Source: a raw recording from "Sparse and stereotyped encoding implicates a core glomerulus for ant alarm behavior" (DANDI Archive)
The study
The authors image odour-evoked calcium signals in the antennal lobe, the brain's first smell centre, of living clonal raider ants (Ooceraea biroi). They ask how alarm pheromones are represented across its glomeruli, and how alike this is between individuals.

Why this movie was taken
It is one of many recordings in which ants received an alarm pheromone, a general odorant or paraffin oil (negative control); it belongs to the unilateral alarm pheromone set and was not chosen for what it shows. A worker aged 97-104 days, expressing GCaMP6s (brighter when calcium rises) in olfactory sensory neurons, received the alarm pheromone 4-methyl-3-heptanone (48%) from 2.3 to 7.3 s. Two-photon imaging of the right antennal lobe; up is lateral, right is anterior, though the picture may be rotated or mirrored. Left: fluorescence. Right: rise over the first two volumes, black (0% or less) to white (+155%); falls are not shown, and movement or depth drift can cause speckle, patches or bright edges. Each frame is a maximum projection of 8 of 33 planes (35-140 µm deep, 15 µm apart), so depth is lost. Sideways movement was corrected, bleaching was not. 40 frames about 1.2 s apart, 0-47.18 s; 0.385 µm per pixel.

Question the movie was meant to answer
Does fluorescence in the antennal lobe change around the odour pulse and, if so, where, when and for how long?

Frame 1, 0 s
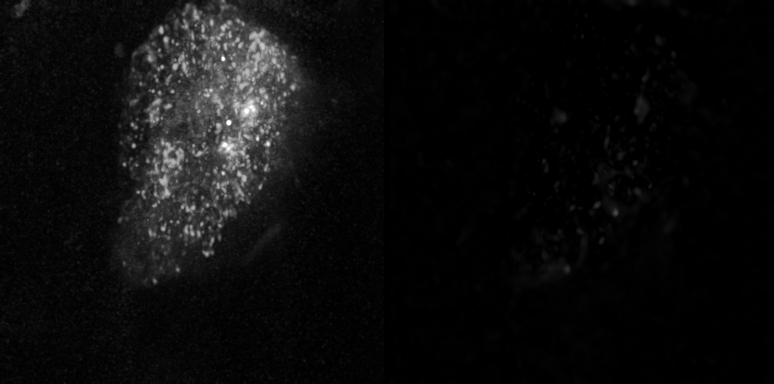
The olfactory sensory neurons of this worker are at rest, about 2 s before 4-methyl-3-heptanone arrives. Their cell bodies lie in the antenna, out of view; GCaMP6s here reports calcium in the axons they send into the antennal lobe. In insects generally, axons sharing a receptor converge on the same glomerulus, a knot of neuropil where they synapse onto projection neurons and local interneurons, and clonal raider ants have roughly 500 of these. An odorant that opens the receptors triggers spikes; at the axon terminals these open voltage-gated calcium channels, driving transmitter release and brightening GCaMP6s. The pulse therefore tests which glomeruli receive alarm pheromone input, and whether that input is sparse or broad.

The lobe already glows across its whole extent, reflecting resting calcium and indicator abundance, so brightness alone does not mean activity. The many small bright grains are much smaller than glomeruli; they are probably axonal swellings, indicator aggregates or autofluorescent granules, which could accumulate in an ant this old. No glomerulus stands out as active: the rise map holds only faint, scattered specks and a few dim patches. Because this volume is itself part of the baseline, that near-darkness is largely built in, and the residue could be noise, slight movement or small spontaneous fluctuations.

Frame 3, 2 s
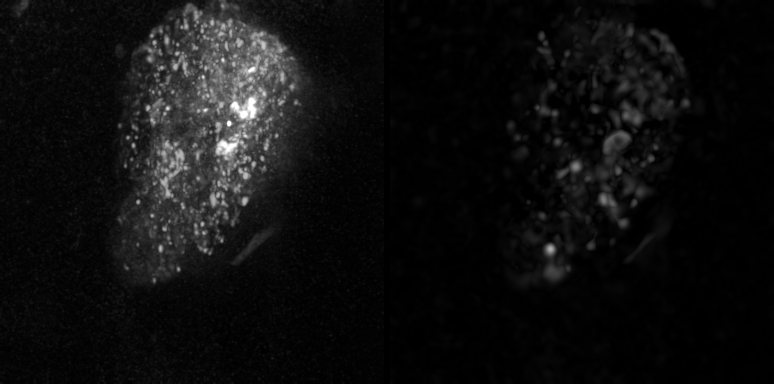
The antennal lobe is only just meeting the pheromone: this volume falls about 0.1 s after the nominal onset, leaving little time for odour to reach the antenna, spikes to travel to the lobe and slow GCaMP6s to brighten. The rise map nevertheless lights up weakly across much of the lobe, and two bright clusters near its anterior-middle part grow larger and brighter, one matching an oval patch of roughly glomerular size.

That oval could be the first calcium entering the axon terminals of one responsive glomerulus, but I would not call it a response yet. One cluster was already growing a volume earlier, before the odour. The grains have also rearranged, speckle has spread and the lobe's rim has brightened, which fits the brain shifting in depth, probably through muscle or haemolymph movement. Calcium onset and tissue motion may overlap here; a true response should persist in the same place.

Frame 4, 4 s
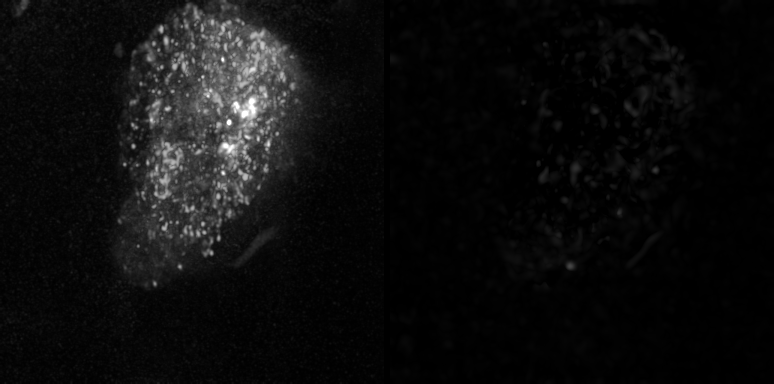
The sensory axons show no clear alarm-pheromone response yet, although the nominal pulse has been on for about 1.3 s. The oval rise has vanished from its place, and most other patches have faded with it while the grains rearranged again. Sustained receptor drive should hold calcium up, and GCaMP6s decays slowly enough that a real signal should leave a remnant. This weakens the idea of a responding glomerulus: the earlier brightening was more likely the brain shifting in depth and then moving back toward its baseline position.

What remains is faint speckle and a thin ring around the lateral of the two bright clusters, a different site from the oval. A rise confined to an outline suggests residual displacement rather than calcium filling a glomerulus.

The receptors may still be awaiting enough odour, or a small response may be hidden by the bright grains or lie in planes not shown.

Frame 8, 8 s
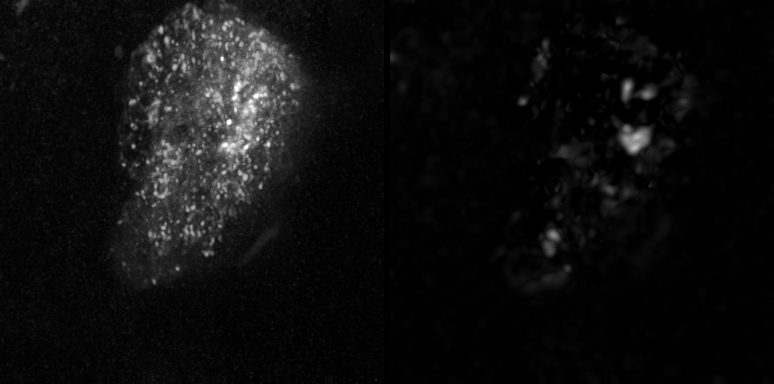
The alarm pheromone now appears to be driving a small group of sensory axons. One compact, heart-shaped patch in the anterior-middle lobe, roughly glomerular in size, first rises about 2.5 s after nominal onset, strengthens over the next two volumes and stays bright about 1.2 s after nominal offset. This persistence in one place is what the earlier flickers lacked. A filled rise of this shape fits calcium entering the converged terminals of axons sharing one receptor. The delay probably combines odour travel to the antenna with slow calcium and indicator build-up.

Two smaller spots just lateral to it follow, one visible by 6 s and the other clearer by 7-8 s. They could be neighbouring glomeruli recruited more weakly or later, but the bright grains beside them also rearranged, so tissue shift may contribute. Posterior and rim patches are less consistent and remain doubtful. Most of the lobe stays dark, suggesting sparse input in the planes shown. Sustained signal after offset could reflect lingering odour, continued firing or slow GCaMP6s decay.

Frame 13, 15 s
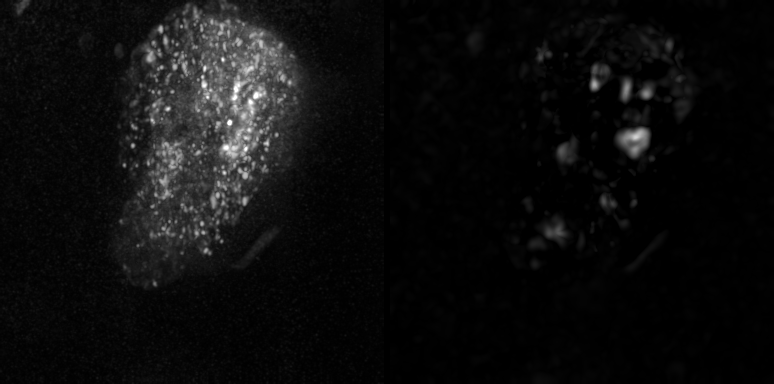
The main responding axons are still loaded with calcium about 7 s after the alarm pheromone nominally ended. The heart-shaped patch keeps its place and nearly the same brightness, apart from a dip of about a quarter at 12 s that recovers within one volume, and the two spots lateral to it persist as well. GCaMP6s is slow, but not this slow: in mouse sensory neurons its signal falls with a time constant of about 0.7 s after a spike [PMC5898788]. The axons are therefore likely still firing, perhaps because concentrated odour lingers in the air or on the antenna, or unbinds slowly. Slow calcium clearance could add to this.

A fourth, curved patch appears just posterior to those spots by 10 s and fills out by 15 s, possibly a weaker or later glomerulus. A dimmer central patch also lasts but changes outline.

Around 15 s the grains rearrange and a far lateral-posterior patch disappears, marking it as probable motion. The heart loses only a small lobe through that shift, which strengthens the calcium reading, although lasting depth drift could still feed the weaker patches.

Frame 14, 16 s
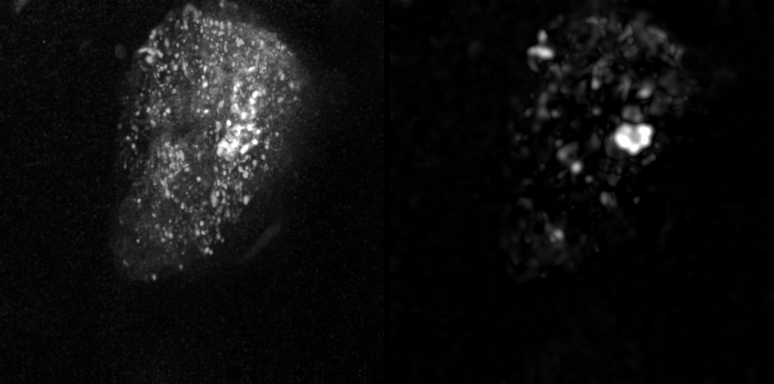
The axons of the main responding glomerulus still hold high calcium about 9 s after the alarm pheromone nominally ended, but their sudden jump in signal is probably mostly a change in which part of the glomerulus is in view. Within one volume the rim of the heart-shaped patch roughly doubles or triples, reaching the top of the scale, while its centre barely changes. In the same volume the grains rearrange across the whole lobe, speckle spreads laterally and a bright structure returns at the lateral-posterior rim. The grains now resemble the displaced volume at 2 s more than the two resting volumes.

That resemblance helps the calcium reading. At 2 s, before odour could act, most of this rim was no brighter than at rest; now, at a similar tissue position, it is far brighter. The axons are therefore truly loaded, and the shift has exposed them better. A renewed burst of firing could add to the jump, but nothing here requires it. The ring-like form fits other work: in honeybees, stained sensory axon branches lie mainly in the outer region of each glomerulus [PMC4148592].

The elongated lateral spot and the curved patch weaken with the shift. A dim patch just lateral to the heart appears with it, at the bright grain cluster that also brightened at 2 s, so displacement explains it best.

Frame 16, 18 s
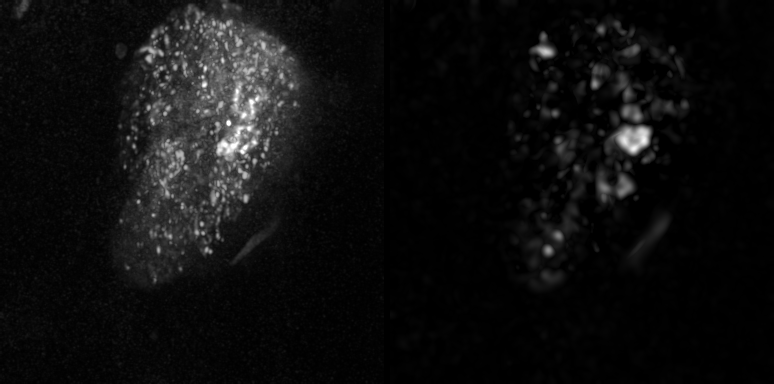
The main responding axons still hold high calcium about 11 s after the alarm pheromone nominally ended. The heart-shaped patch stays at or near the top of the scale at 17 s, then dims at 18 s while keeping its outline and paler centre. The loss is nearly all in the rim, which falls by more than a quarter, while the centre hardly changes. Falling firing should dim terminals throughout the glomerulus, so a small depth change is the likelier cause.

The brain did move in that volume: lateral speckle thinned, the medial tip extended and a streak outside the lobe brightened. That streak lies beyond the glomerular neuropil, so its rise is more likely displacement than odour input.

A new hollow, two-part patch medial to the heart appears with this shift; without earlier growth, I would not yet call it a recruited glomerulus. The rounded patch just lateral to the heart persists, but it sits on the bright grain cluster, and that cluster shone at least as strongly at 2 s, before odour could act. Its persistence is therefore weak evidence for a second responding glomerulus and fits tissue that has stayed displaced since 16 s.

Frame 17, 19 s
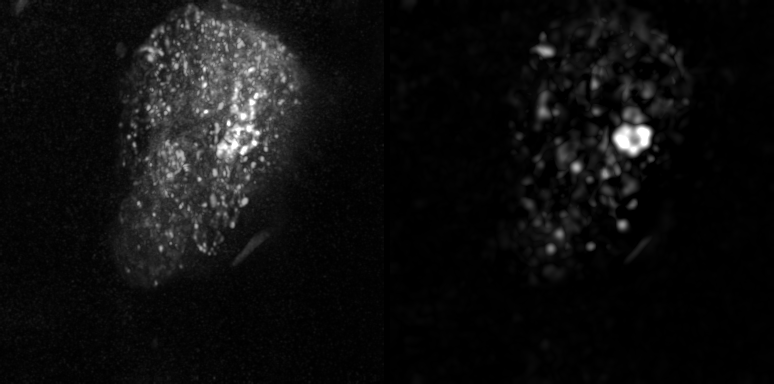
The main responding axons are still loaded with calcium about 12 s after the alarm pheromone nominally ended, and the dip at 18 s was not the start of a decay. The heart-shaped patch returns to the top of the scale within one volume, as a thick ring around a dimmer core, and its site brightens in the fluorescence too.

Renewed firing could produce this jump, but the lobe moved again: grains rearranged, speckle spread, the medial tip retracted and the streak outside the lobe faded. The centre of the ring stays level through both the dip and the rebound, so the rim's swings probably reflect terminals leaving and re-entering the sampled planes, over calcium that stays high. The ring still suits terminals concentrated in the glomerulus's outer layer.

The two-part medial patch largely breaks up, which supports displacement over a recruited glomerulus. The rounded lateral patch holds its level; lying over bright grains that moved into view with the 16 s shift, it cannot show whether another set of axons is being driven.

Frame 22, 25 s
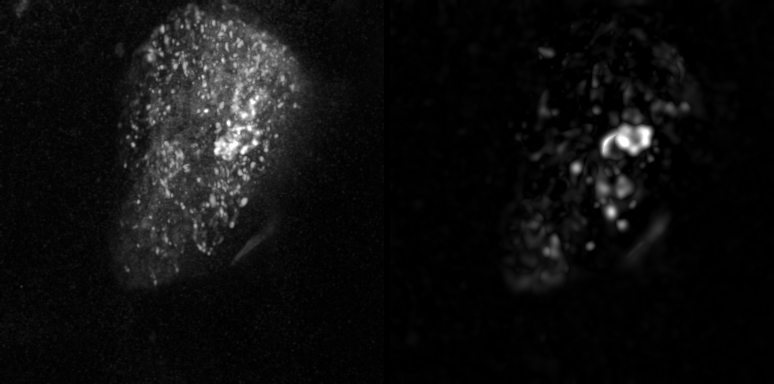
The main responding axons remain loaded with calcium about 18 s after the alarm pheromone nominally ended, but a slow decline is now detectable. The ring's rim stays near the top of the scale with small ups and downs, while its centre, which is least disturbed by the movement, falls step by step from about a doubling of fluorescence at 19 s to a rise of about three quarters at 25 s. That is far slower than GCaMP6s decay, so it probably follows odour gradually clearing, firing adapting or calcium slowly being removed; a slow depth drift could add to it.

A crescent hugging the ring's posterior side looks like a newly recruited glomerulus, but it appears at 23 s, largely vanishes at 24 s and returns brighter at 25 s. GCaMP6s could hardly switch off and on that fast. The medial two-part patch, the medial tip and the streak outside the lobe come and go with it, so the brain is moving back and forth. The crescent traces the edge of the oval that brightened at 2 s, before odour could act, and is probably the same well-labelled structure re-entering the sampled planes.

The rounded lateral patch drops by half at 25 s in the same movement, another sign that tissue position drives it.

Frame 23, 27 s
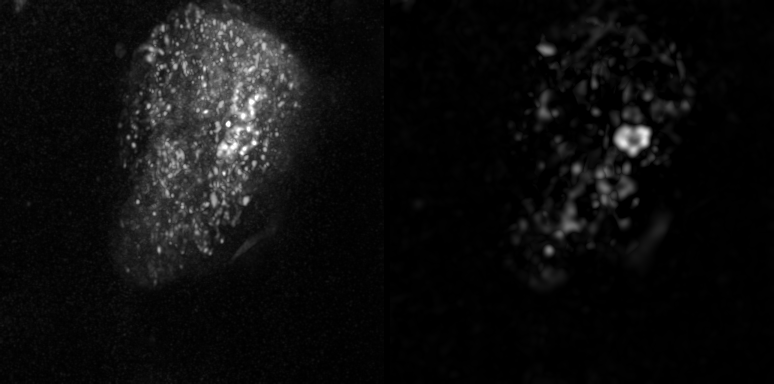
The main responding axons still hold raised calcium about 19 s after the alarm pheromone nominally ended, and their slow decline continues. The ring keeps its place and outline, but its rim loses about a fifth within this volume, becoming more even, and its core darkens a little further. The core's fall continues a trend already running for several volumes, so odour clearing or firing adapting is likely; the larger step in the rim comes with movement and is probably partly depth change.

The crescent on the ring's posterior side vanishes again within one volume, too abruptly for GCaMP6s in a strongly loaded glomerulus. The grains rearrange with it, the streak outside the lobe fades and the medial tip weakens, so the crescent probably left the sampled planes.

The rounded lateral patch stays as faint as at 25 s, which does not help to separate weak input from displaced grains. The medial two-part patch persists but thins and changes outline, while new posterior-medial patches appear; displacement remains likelier than recruitment there.

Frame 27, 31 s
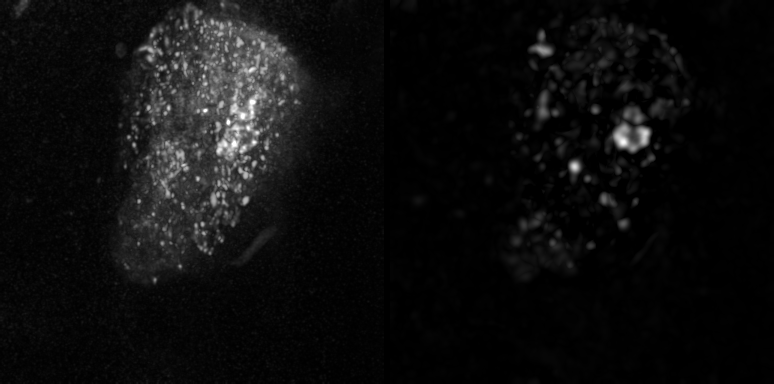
The main responding axons still hold raised calcium about 24 s after the alarm pheromone nominally ended, but their signal is easing. The ring keeps its place while its core loses about a third of its remaining rise between 27 and 31 s, volume after volume, and a gap opens toward the patch lateral to it. The rim falls less evenly, with a partial rebound at 29 s. Such slow loss would fit odour gradually clearing or firing adapting, rather than GCaMP6s decay alone, though depth drift could contribute.

The rounded lateral patch strengthens at 28 s, drops at 29 s, recovers at 30 s and drops again by 31 s. Swings of about a third each volume, while the neighbouring ring declines, look more like bright grains moving through the sampled planes than a second glomerulus under steady drive.

The medial patches largely disappear by 31 s as the grains rearrange, further weakening them as odour responses. A compact spot posterior-medial to the ring, present on and off since 16 s and raised already at 2 s before odour could act, flickers too and is bright at 31 s. Much smaller than the ring, it is probably a bright grain shifting in depth.

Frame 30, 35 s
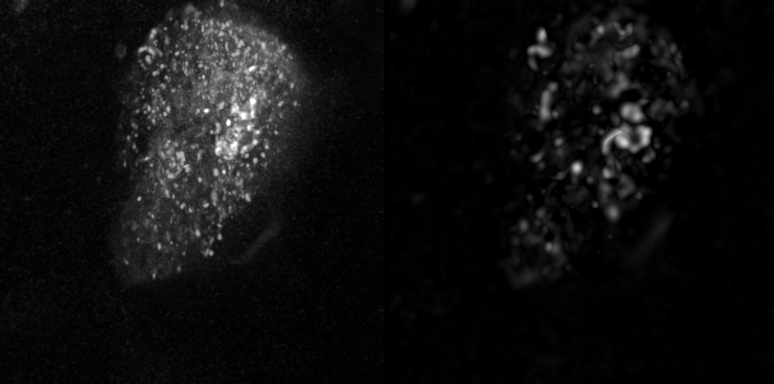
The main responding axons still hold raised calcium about 28 s after the alarm pheromone nominally ended. The ring dims as a whole between 31 and 33 s, its core losing about half of what rise remained, and then holds roughly level to 35 s with its place and dark core unchanged. This is consistent with firing or residual odour declining slowly, though depth drift could produce a similar loss.

The rounded lateral patch brightens from 31 to 33 s and stays up, but only returns to the level it had at 28 and 30 s. Speckle spreads through the lateral lobe at the same time, and the patch overlies bright grains, so better-labelled tissue moving into the sampled planes explains it more simply than a glomerulus with slower kinetics.

The crescent on the ring's posterior side returns, faint at 33 s and clear at 34 and 35 s, as patches medial to the ring appear and rearrange. Recurrence at the same site suggests a real structure repeatedly entering view, rather than newly recruited axons. The compact posterior-medial spot stays bright through these volumes, but its small size still favours a displaced grain.

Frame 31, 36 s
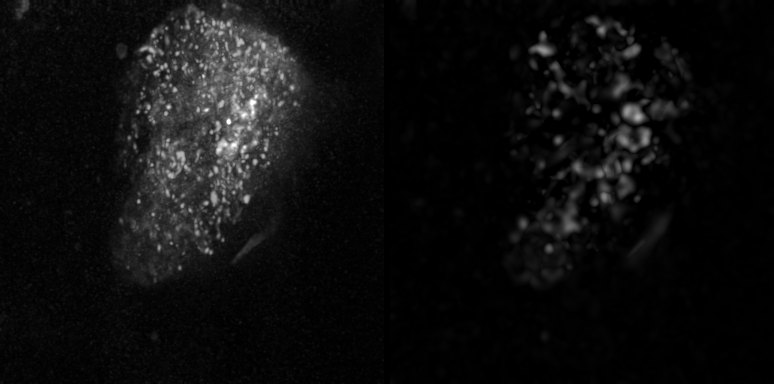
The main responding axons show less signal about 29 s after the alarm pheromone nominally ended. The ring keeps its outline and dark core but its rim loses more than a third within one volume, leaving it dimmer than the rounded patch lateral to it. Some of this may continue the slow easing as firing declines, but a step this large in a glomerulus that has been fading slowly is probably mainly depth change, because the brain moved again.

The lateral patch holds its level. Since it overlies bright grains that shone as strongly at 2 s, before odour could act, its steadiness here need not mean that another set of axons is keeping its calcium longer.

The crescent fades to a faint trace at once, again too fast for calcium clearance alone. The streak outside the lobe strengthens rather than fading with it, so the two do not always move together, and the tissue probably tilts or deforms as well as shifting in depth.

The compact posterior-medial spot dims sharply as patches spread medially and the grains rearrange, which favours displacement over newly recruited glomeruli.

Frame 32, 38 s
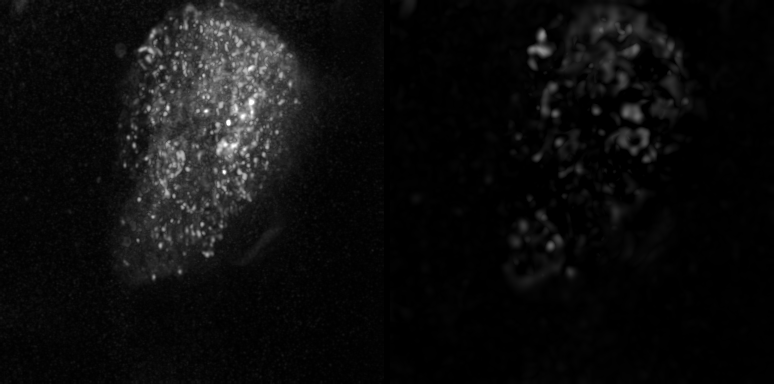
The main responding glomerulus still holds some raised calcium about 30 s after the alarm pheromone nominally ended, but its signal is dimmer. The ring keeps its outline and dark core while its rim loses about 40% within one volume, and the rounded patch lateral to it falls by the same fraction. Such a parallel drop in two structures would fit falling firing if both were odour-driven, but it fits a shared displacement at least as well, and the lateral patch has followed tissue position before.

The brain clearly moved: the patches medial to the ring almost all vanish at once, the streak outside the lobe fades, and hazy patches spread through the lateral lobe while the medial tip gains an outline. Loss this abrupt across many sites points to displacement rather than calcium clearance. The ring survives it in place, and having arisen during the pulse at a stable tissue position, it remains the one credible lasting odour response. The lateral patch also survives, but it first became clear only when the tissue shifted at 16 s.

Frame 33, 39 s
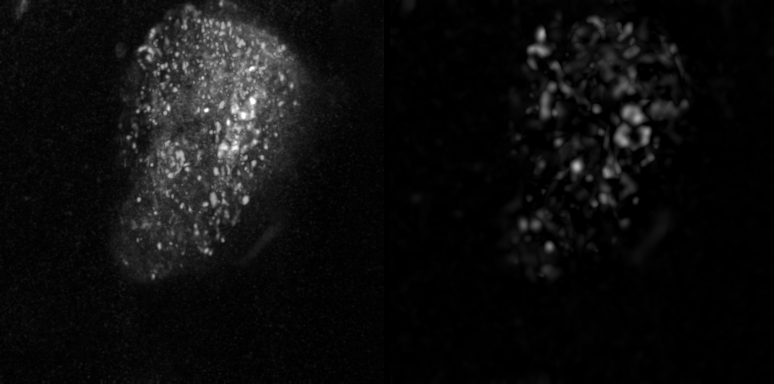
The main responding glomerulus regains signal about 31 s after the alarm pheromone nominally ended, so most of the dimming at 38 s was not calcium loss. The ring's rim roughly doubles in brightness within one volume, and the rounded patch lateral to it brightens by more than half, the two staying about equal. A joint rebound could mean renewed firing, but the brain moved in the same volume. The patches medial to the ring return, the compact posterior-medial spot flares, the streak outside the lobe reappears faintly and the medial tip loses its outline. Sites that vanished and returned within two volumes are probably tissue re-entering the sampled planes.

The ring's core does not share the rebound; it stays almost dark. Renewed firing would be expected to lift it too, so displacement is the better explanation, and the core's loss since 17 s may be the truer record of fading calcium, or of the slice settling away from it.

The rim remains raised, probably through lingering odour, prolonged firing or slow clearance, although lasting depth drift could add to the apparent rise.

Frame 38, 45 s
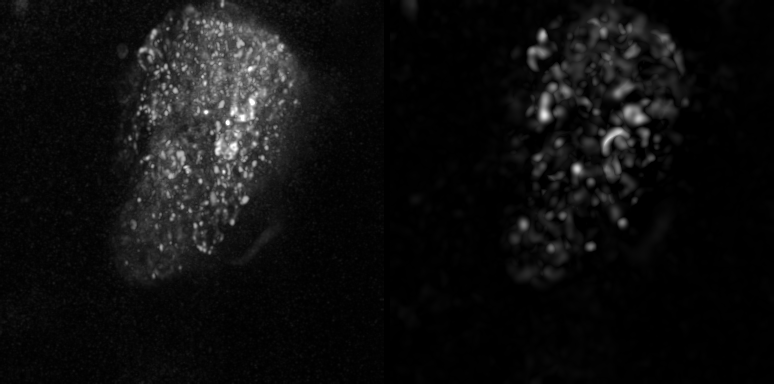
The main responding axons lose much of their signal by about 37 s after the alarm pheromone nominally ended. The ring is weaker from 40 s, with a small rebound at 42 s, its posterior core partly fills by 42-44 s, and at 45 s it breaks into dim pieces for the first time. The gradual part fits firing fading as odour clears or receptors adapt.

The last step is probably mostly displacement: a thin, sharp crescent flares on the ring's posterior-lateral side within that volume, and its site gains bright grains in the fluorescence. It follows the edge of the oval seen at 2 s, before odour could act, so it is probably the same well-labelled structure. The patches medial to the ring vanish at 41 s and return by 44 s, again too fast for calcium clearance and reloading alone.

The rounded lateral patch halves at 41 s, recovers fully at 42 s and is brightest at 45 s, when speckle across the lateral lobe also peaks. Rising as the odour-driven ring fades, in step with displaced tissue, it looks less and less like a second response. The elongated patch at the posterior margin grows from 41 to 45 s; with this motion, I would not call it late recruitment.

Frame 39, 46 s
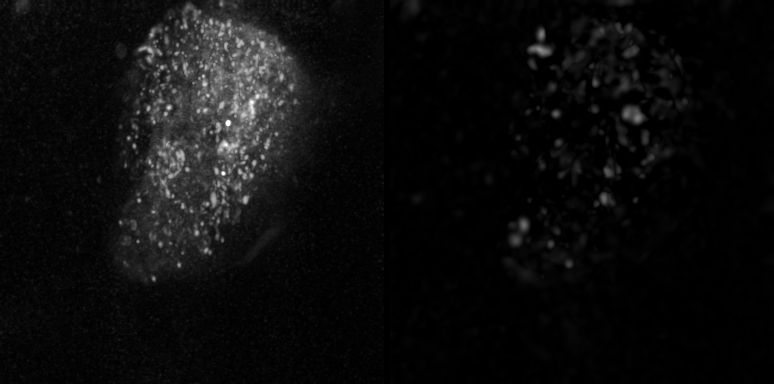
The main responding axons have lost most of their visible calcium signal about 39 s after the alarm pheromone nominally ended. Only two faint strips remain of the ring, either side of its dark core, and its site dims in the fluorescence too. The fading since 40 s probably includes a real fall in firing, but this last step is too widespread to be calcium alone. The sharp crescent, the compact posterior-medial spot and the elongated posterior-margin patch all vanish or nearly vanish within the same volume, so the brain moved again.

Speckle thins across the lobe and the grains look more like the resting volumes than they did at 45 s, so the tissue is probably nearer its baseline depth, although hidden falls would also leave the map dark. The rounded patch lateral to the ring loses more than a third of its rise in the same step. What remains is no more than it showed at 2 s, when displacement alone had brightened its site, so it does not require axons that stay loaded longer. Far lateral-posterior and medial-tip patches remain, so realignment is incomplete.

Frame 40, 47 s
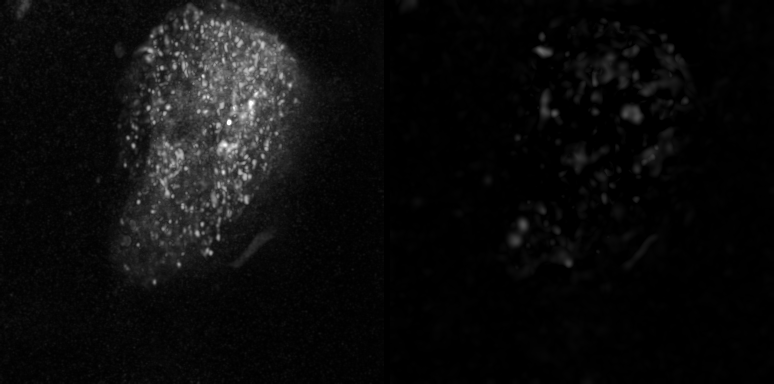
The main responding axons have now lost almost all visible calcium rise, about 40 s after the alarm pheromone nominally ended: the ring's last two strips shrink to barely detectable traces. The brain moved again, since the posterior-margin patch and the streak outside the lobe return while two compact medial spots vanish. The grains now resemble the resting volumes more than at any time since 15 s, and the ring stays dark whether that streak is faint, at 46 s, or clear, as now. Both strengthen the reading that firing and calcium really have fallen, although depth drift could still hide active terminals.

The rounded lateral patch dims but stays in place; its fluorescence is no higher than at rest, so its remaining rise is probably residual displacement. A hazy star-shaped patch posterior-medial to the ring's site appears too late and too abruptly to count as recruitment.

Overall, the recording best supports sparse input: one convincing glomerulus, rising seconds after onset and far outlasting the pulse. The two small spots that grew lateral to it from 6 to 8 s are the best candidates for weaker input; the rounded patch is not. With this much motion and no repeat within this recording, the exact time course remains uncertain.

